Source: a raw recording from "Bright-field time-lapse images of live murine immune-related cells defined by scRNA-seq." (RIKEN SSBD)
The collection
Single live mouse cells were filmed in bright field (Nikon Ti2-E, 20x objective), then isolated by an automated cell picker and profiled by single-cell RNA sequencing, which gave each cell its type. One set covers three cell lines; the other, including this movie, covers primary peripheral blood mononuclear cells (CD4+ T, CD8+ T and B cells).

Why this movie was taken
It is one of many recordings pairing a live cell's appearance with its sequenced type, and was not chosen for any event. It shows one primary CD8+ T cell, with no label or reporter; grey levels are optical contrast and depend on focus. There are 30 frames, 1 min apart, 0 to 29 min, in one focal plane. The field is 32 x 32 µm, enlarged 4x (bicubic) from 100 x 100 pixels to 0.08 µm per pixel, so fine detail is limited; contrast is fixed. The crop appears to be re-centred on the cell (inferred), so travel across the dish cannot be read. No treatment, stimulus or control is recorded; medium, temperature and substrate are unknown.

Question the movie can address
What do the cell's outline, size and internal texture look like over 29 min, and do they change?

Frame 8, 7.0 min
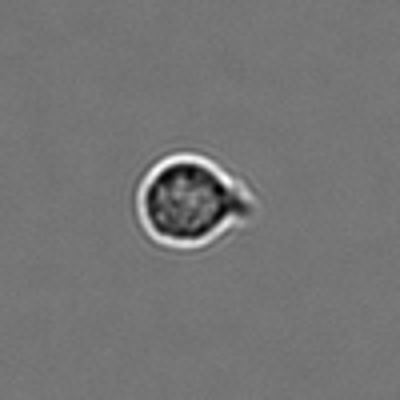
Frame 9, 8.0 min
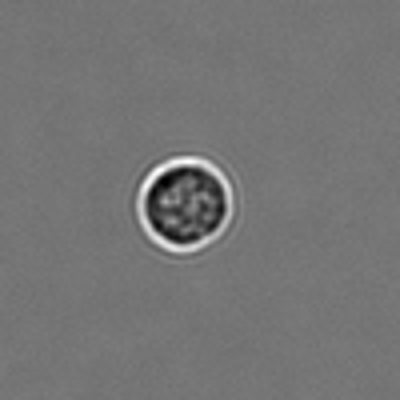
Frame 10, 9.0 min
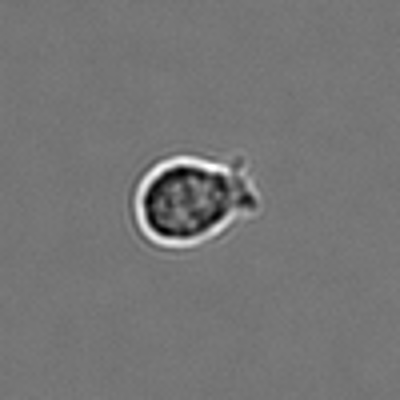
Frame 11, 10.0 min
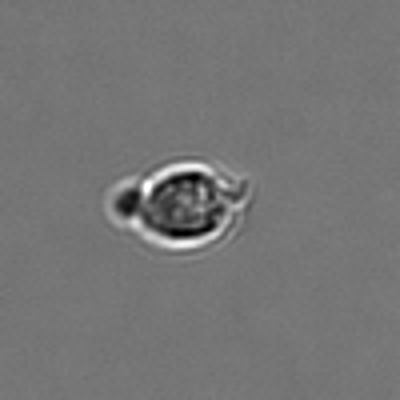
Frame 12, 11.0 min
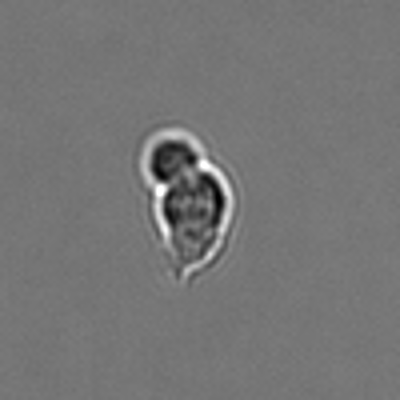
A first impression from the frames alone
A CD8+ T cell repeatedly switches between a full sphere and polarised shapes without settling in either. Seen: the cell is round for 0-6 min, deforms at 7 min, and is round again at 8, almost fully at 14, then at 15-17, 20-22 and 24-25 min. Strongly deformed shapes fall between these (9-13, 18-19, 23, 28-29 min). Most switches finish within one 1-min frame, and nearly every recovery returns to a dark interior about 6.0-6.3 µm across. Known: crawling lymphocytes usually keep a front and rear for minutes, and resting ones stay round. Inference: this cell may behave as an excitable system that starts polarity but cannot stabilise it, perhaps for lack of adhesion or chemokine. Tipping on end does not easily explain the round frames, because the 13- and 23-min bodies are only about 4.5-5 µm wide. Small protrusions such as the one at 7 min could still be hidden by rolling, and 1-min sampling may miss or merge bouts.

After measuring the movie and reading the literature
Drifting T cell repeatedly deforms and rounds up
One mouse killer-type T cell, probably not stuck to the dish, narrowed and stretched four times in half an hour, and three of those times was seen to return within a minute to nearly the same 6.2 µm ball.

First the limits: this is one cell. None of five other movies (0 of 5) repeats the full switching, the cause was not tested, and cell height is unseen.

In this movie a mouse CD8+ T cell does alternate between a ball and strongly deformed shapes. It is round in 17 of 30 frames, deformed in 10 and intermediate in 3. The deformed frames form five bouts. In four (9-13, 19, 23, 28-29 min) the body itself narrows, its largest inscribed circle falling from 5.9 µm to 4.5-5.3 µm. At 7 min the body is unchanged and only a protrusion shows. Three recoveries from body change are seen, each between consecutive frames, to a round diameter of 6.17 +/- 0.06 µm. At 10-12 min a bulge sits at one pole and a ragged tail at the other, like a front and rear, though no marker proves this.

Could the single projection produce it? A cigar-shaped body on end would give a disc near 5 µm, not 6.2 µm. A body with three unequal axes could look round at one special tilt, but it would have to hold that tilt for seven frames and regain it repeatedly. The 7-min protrusion could simply have rolled from view. Enlargement from 0.32 µm pixels cannot make changes of several µm. Projected area rises from 29.9 to 34.8 µm2 when deformed, so constant volume is plausible but not shown.

Registering the faint background recovers the cell's travel: 8.75 µm/min, 238 µm net in nearly one direction, continuing while round. Its jitter while round (1.2-1.5 µm per axis per minute) is near that calculated for a free sphere by a wall, and five times that of a still CD4+ cell from the same plate. I infer a loose, carried cell. Against poor adhesion as a sufficient cause, three of three other CD8+ cells also drift but stay polarised or irregular. Speed rose during the movie, so state and time are confounded, and flow may help to align the cell.

An excitable or periodic system is not established: there is no clear period, and bout number fits shuffled frames (P=0.10).

No source paper was found. The nearest known result is PMC8173256: T cells failing to migrate on CXCL12/VCAM-1 cycle between elongated and round with regular cAMP oscillations of about 212 s. PMC10562802 reports transient polarisation and swimming without adhesion in naive human T cells. What is left as new is an irregular example in one primary mouse CD8+ cell, without recorded stimulus and probably unattached. Measuring drift and shape across the whole collection would test whether it is more than one cell's habit.

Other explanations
(1) Rolling or tipping of one persistently shaped cell. For: the cell drifts; rolling without slip would allow up to 0.45 turn/min; a body with three unequal axes (about 10 x 6.2 x 4.7 µm) could project as a 6.2 µm disc at one particular tilt, and height is not seen. Against: a cigar-shaped body on end would give about 5 µm; the special tilt would have to be held for 7 frames in a row and recur at 14-17, 20-22 and 24-25 min. About 7% for the four body changes, 40-50% for the 7-min protrusion. (2) Cell swap by the tracker. Against: no second cell in the field, steps <=12.2 µm, closure 28/28, constant size; <3%. (3) Focus, display or interpolation. Against: whole-outline changes of several µm against 0.32 µm pixels; <2%. (4) Passive deformation by flow. For: the long axis lies on average nearer the drift heading than chance (about 33 degrees against 45, n=10, not tested for significance) and speed rises with time. Against: bulges, spikes and tails at opposite poles, and perfectly round frames at similar speed, including the late fast part (20-25 min); about 5%. (5) Damage or apoptotic blebbing. Against: repeated return to the same size; about 5%. (6) A regular cycle of about 3.5 min aliased by 1-min sampling: cannot be resolved. (7) Stage creep and not cell drift: if the background is a camera pattern the stage could add motion. Against: still CD4 cell (other movie only) and large jitter; about 15%.

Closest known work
PMC8173256 (opened), nearest: T cells that failed to migrate on CXCL12/VCAM-1 made repetitive elongation/retraction cycles, rounding up and re-elongating in another direction (mean about 108 degrees), with regular cAMP oscillations of 211.8 s. Same: sphere-elongated-sphere cycling in single T cells. Differs: chemokine and adhesion ligand present, transfected sensor cells, regular period. Left as new: irregular cycling in one unlabelled primary mouse CD8+ cell with no recorded stimulus and probably no attachment. PMC10562802 (opened): human naive T cells are rounded at rest, polarise transiently with serum (some <5 min) and stably with CCL21, adhere weakly and can swim without adhesion; contour eccentricity scored over time. Differs: stimulated, human; repeated cycles in a drifting cell not described in the passages read. PMC7010256 (opened): 10-38% of cultured CLL cells polarise spontaneously, scored on one picture. PMC12457651 (opened): resting primary blood T cells are very round and deform after CXCL12. PMC3212573 (abstract only): amoeboid cells make protrusions in liquid.

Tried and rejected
End-on viewing of a cigar-shaped body (rejected by widths for 4 of 5 bouts; not for 7 min). Cell swap (rejected). Regular oscillation (not supported). Faster transport when deformed: not shown (P=0.22). More wandering when deformed or changing: 2.7 against 1.7 µm/min, P=0.06, inconclusive and confounded with time. Strict constant volume: not established, projected area rises and height is unseen. Outer-halo outlines are less exact, especially out of focus (B cell, CD8 plate1_7); registration closure was poor in two comparison movies (CD8 plate1_7 17/28, plate8_47 18/28), so their late drift is uncertain.

